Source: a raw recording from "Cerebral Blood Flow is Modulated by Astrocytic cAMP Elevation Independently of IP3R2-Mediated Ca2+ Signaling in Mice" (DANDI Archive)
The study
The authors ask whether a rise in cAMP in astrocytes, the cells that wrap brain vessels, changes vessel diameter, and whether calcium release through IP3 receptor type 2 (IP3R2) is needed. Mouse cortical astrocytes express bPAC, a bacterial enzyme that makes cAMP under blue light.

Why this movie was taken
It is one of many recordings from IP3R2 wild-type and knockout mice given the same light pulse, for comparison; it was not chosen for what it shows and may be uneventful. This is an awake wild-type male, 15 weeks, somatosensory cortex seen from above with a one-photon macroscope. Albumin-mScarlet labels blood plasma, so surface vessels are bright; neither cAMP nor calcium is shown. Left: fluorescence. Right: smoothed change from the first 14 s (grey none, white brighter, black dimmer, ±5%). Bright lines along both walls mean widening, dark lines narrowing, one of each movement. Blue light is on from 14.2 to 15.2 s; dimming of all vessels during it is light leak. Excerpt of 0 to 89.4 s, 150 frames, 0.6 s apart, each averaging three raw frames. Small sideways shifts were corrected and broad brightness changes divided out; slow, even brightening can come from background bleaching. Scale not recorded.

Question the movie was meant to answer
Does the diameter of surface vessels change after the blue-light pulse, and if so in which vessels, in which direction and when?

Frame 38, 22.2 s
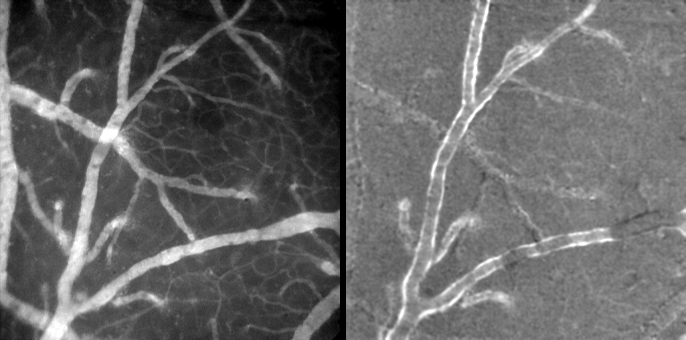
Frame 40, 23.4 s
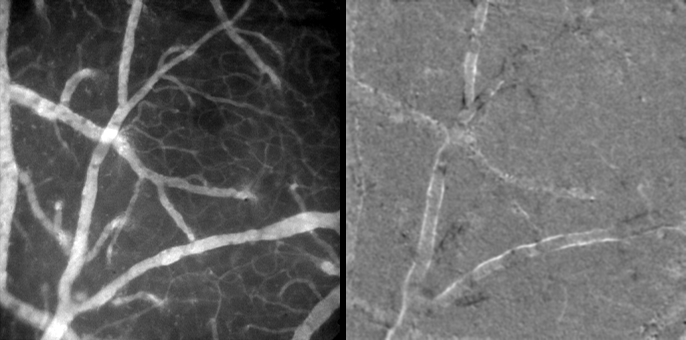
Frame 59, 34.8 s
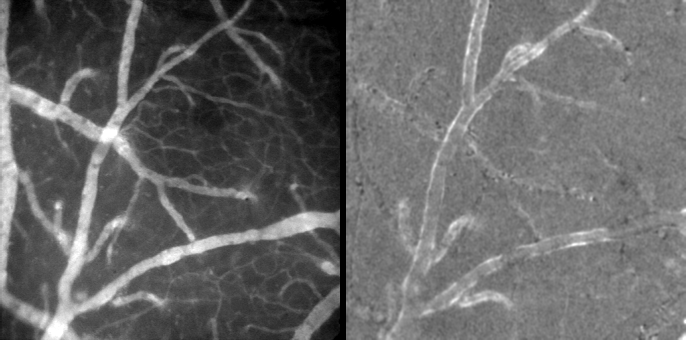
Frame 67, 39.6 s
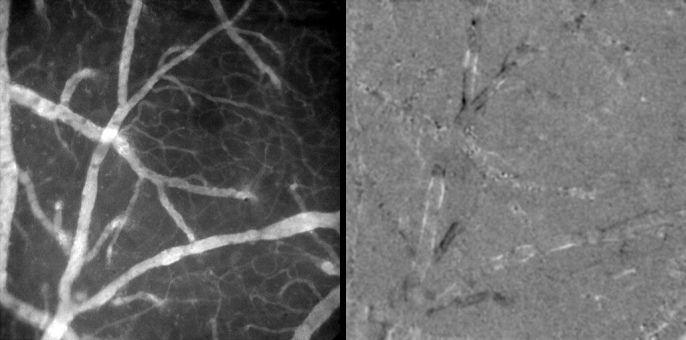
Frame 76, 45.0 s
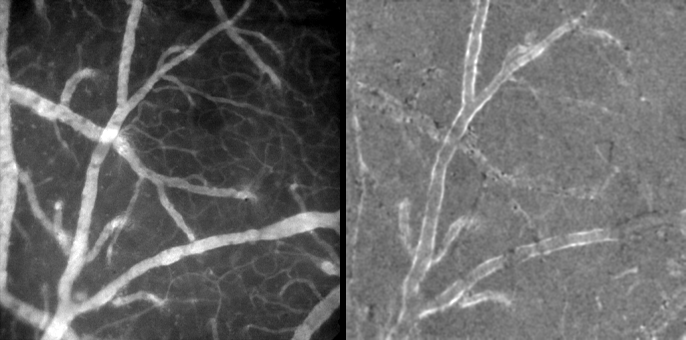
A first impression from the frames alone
A fixed, abrupt boundary divides the artery into a fast-reacting and a slow-reacting segment. Seen: mid-trunk stays wide or near rest while the stretch directly above it narrows (23.4, 25.2, 46.2, 49.2, 79.2, 81.6, 89.4 s). The change always stops at the same place, over about one vessel width. At 22.2 and 22.8 s a thin bright line crosses the lumen there, as if the wall steps in calibre. Mid-trunk joins the slow dilation at 76.2 s, so it is not simply rigid. Known: a pressure pulse crosses such a distance in milliseconds, so pressure alone would not give so sharp a step. Inference: a local change in muscle coverage, gap-junction coupling or wall stiffness may filter out fast tone swings. A vessel overlap or depth change there could also hide wall motion.

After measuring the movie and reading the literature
Sharply bounded still patches in pulsing brain arteries
In one recording of one awake mouse, three stretches of two brain-surface arteries hardly moved while the wall next to them kept narrowing and widening, and two of the three were wider than their neighbours ever became.

Three tests that a cause would need could not be run: re-imaging the same field, seeing muscle or depth, and driving the vessel to its extremes. What follows is firm on the observation and tentative on the reason.

An artery in this movie really does change behaviour at a fixed point. Just below the vein crossing, fast width swings drop from about 4% to about 1.1% within 9 px, less than a vessel width. The point is the same in five of five time windows, including the 14 s before the light, so this pulse did not cause it. Nor is the method blind there: giving the still profiles their neighbour's motion restored full gain in four of four tests.

The reader's two segments become an island. The trunk regains 80% of the motion further down, in phase with the top. The other traced artery has two more still stretches, with gain near zero: three stretches, two of two arteries, one mouse. The bright line at 22.2 s sits at a fixed dark mark and not at the boundary.

Why still? Two of three stretches are wider than their neighbours' maximum, as expected of wall without tone. The third, the one in question, is not: 12.3 px against 13.1 px. The long right patch is dim for its width, which suggests flattening under the skull. Width and gain are also loosely related in other movies. I favour local loss of tone at about even odds, with injury as one unproven cause.

Five arteries in four other movies gave no comparable island; one had a short quiet run where vessels merge. A fifth movie has one unresolved quiet stretch at a crossing, and apparently shares its field with another. The second recording of this animal shows another field, so permanence is unknown.

Could processing have made it? Averaging three frames (0.6 s) dulls fast motion equally along the vessel and cannot make a local step. Shift correction and brightness division are broad, also unable to do so. The flat projection without depth could hide an overlapping vessel or flattening, and this remains open. The 89 s excerpt limits the claim to that period.

The source paper was unavailable. Patchy vasomotion between vessels is known (PMC12361817), as are wide, poorly moving arterioles in amyloid mice. What is left is a sharp fixed step within one artery. Practical point: a width measured on such a patch would miss the artery's response.

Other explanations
(a) External restraint or flattening by thinned skull, dura or adhesions (about 20%). For: dataset mostly imaged through thinned skull; the long right patch has 58-67 brightness units per px of width, against 88-101 in that artery's moving stretches. Against: short right patch (93) and trunk patch (81-92) are normal. Could apply to one patch only.
(b) Natural patchiness of muscle, innervation or coupling (about 17%). For: fixed sharp borders in a young wild-type mouse; fits the trunk patch, which is not unusually wide. Against: no clear case in 5 comparison arteries, though numbers are small.
(c) Overlap with a second vessel, depth or focus hiding wall motion (about 10%). For: one-photon projection with no depth; one patch edge is blurred (4 px). Against: other edges 1.5-3 px; width injection is recovered fully in the patches; no second vessel seen entering.
(d) Threshold, bleaching, registration or averaging artefact (<3%). Two thresholds agree, 5 of 5 time windows agree, injection works.
(e) This blue-light pulse or its cAMP (<3%). Gain 0.18 before and 0.23 after. Earlier exposures cannot be excluded.
(f) Gap-junction block at the trunk boundary: not supported, since the far side moves in phase (r 0.97); a global or bypassing signal would also give this, so coupling inside the patch is untested.

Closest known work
Nearest opened: PMC12361817 (passages), awake mouse cortex. It says cerebral vasomotion is patchy, with some vessels oscillating while adjacent ones are quiescent, and describes a 'local rhythmic dance' of vascular segments. Same: uneven motion in space. Differs, and what is left as new: within one artery, a step from moving to nearly still in about one vessel width, at a fixed place, with moving wall again beyond it.
- PMC12096159 (opened, passages): in amyloid mice vasomotion falls and pial arterioles widen with age, before loss of muscle actin. Same: wide with little motion. Differs: aged disease model, field averages, no border.
- PMC9481242 (opened, passages): optogenetic constriction of pial arterioles limited to tens of microns; high laser power damages walls. Same: tone can differ over short lengths. Differs: imposed.
- PMC10487464 (opened, passages): same kind of preparation.
- PMC12337775 (abstract only): arterial endothelial gap junctions carry dilation.
- PMC4487786 and PMC7028316 (not openable): a description of focal muscle loss there is unchecked.

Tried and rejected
- Drift, focus, bleaching, threshold as cause: rejected.
- Insensitivity of the measurement in wide patches: rejected by injection, 4 of 4.
- Onset with the pulse: rejected.
- Bright line at 22.2 s as the wall step: lies at a fixed mark above it.
- Pure low-pass filter: only partly, slow gain is also low.
- 'All still patches are bulges': rejected for the trunk patch.
- My earlier statement that five arteries came from five movies: wrong; they came from four movies, and 400 and 401 seem to share a field.
- rec_16130400 run near (249,142): tracing error.
- First script failed, rerun.

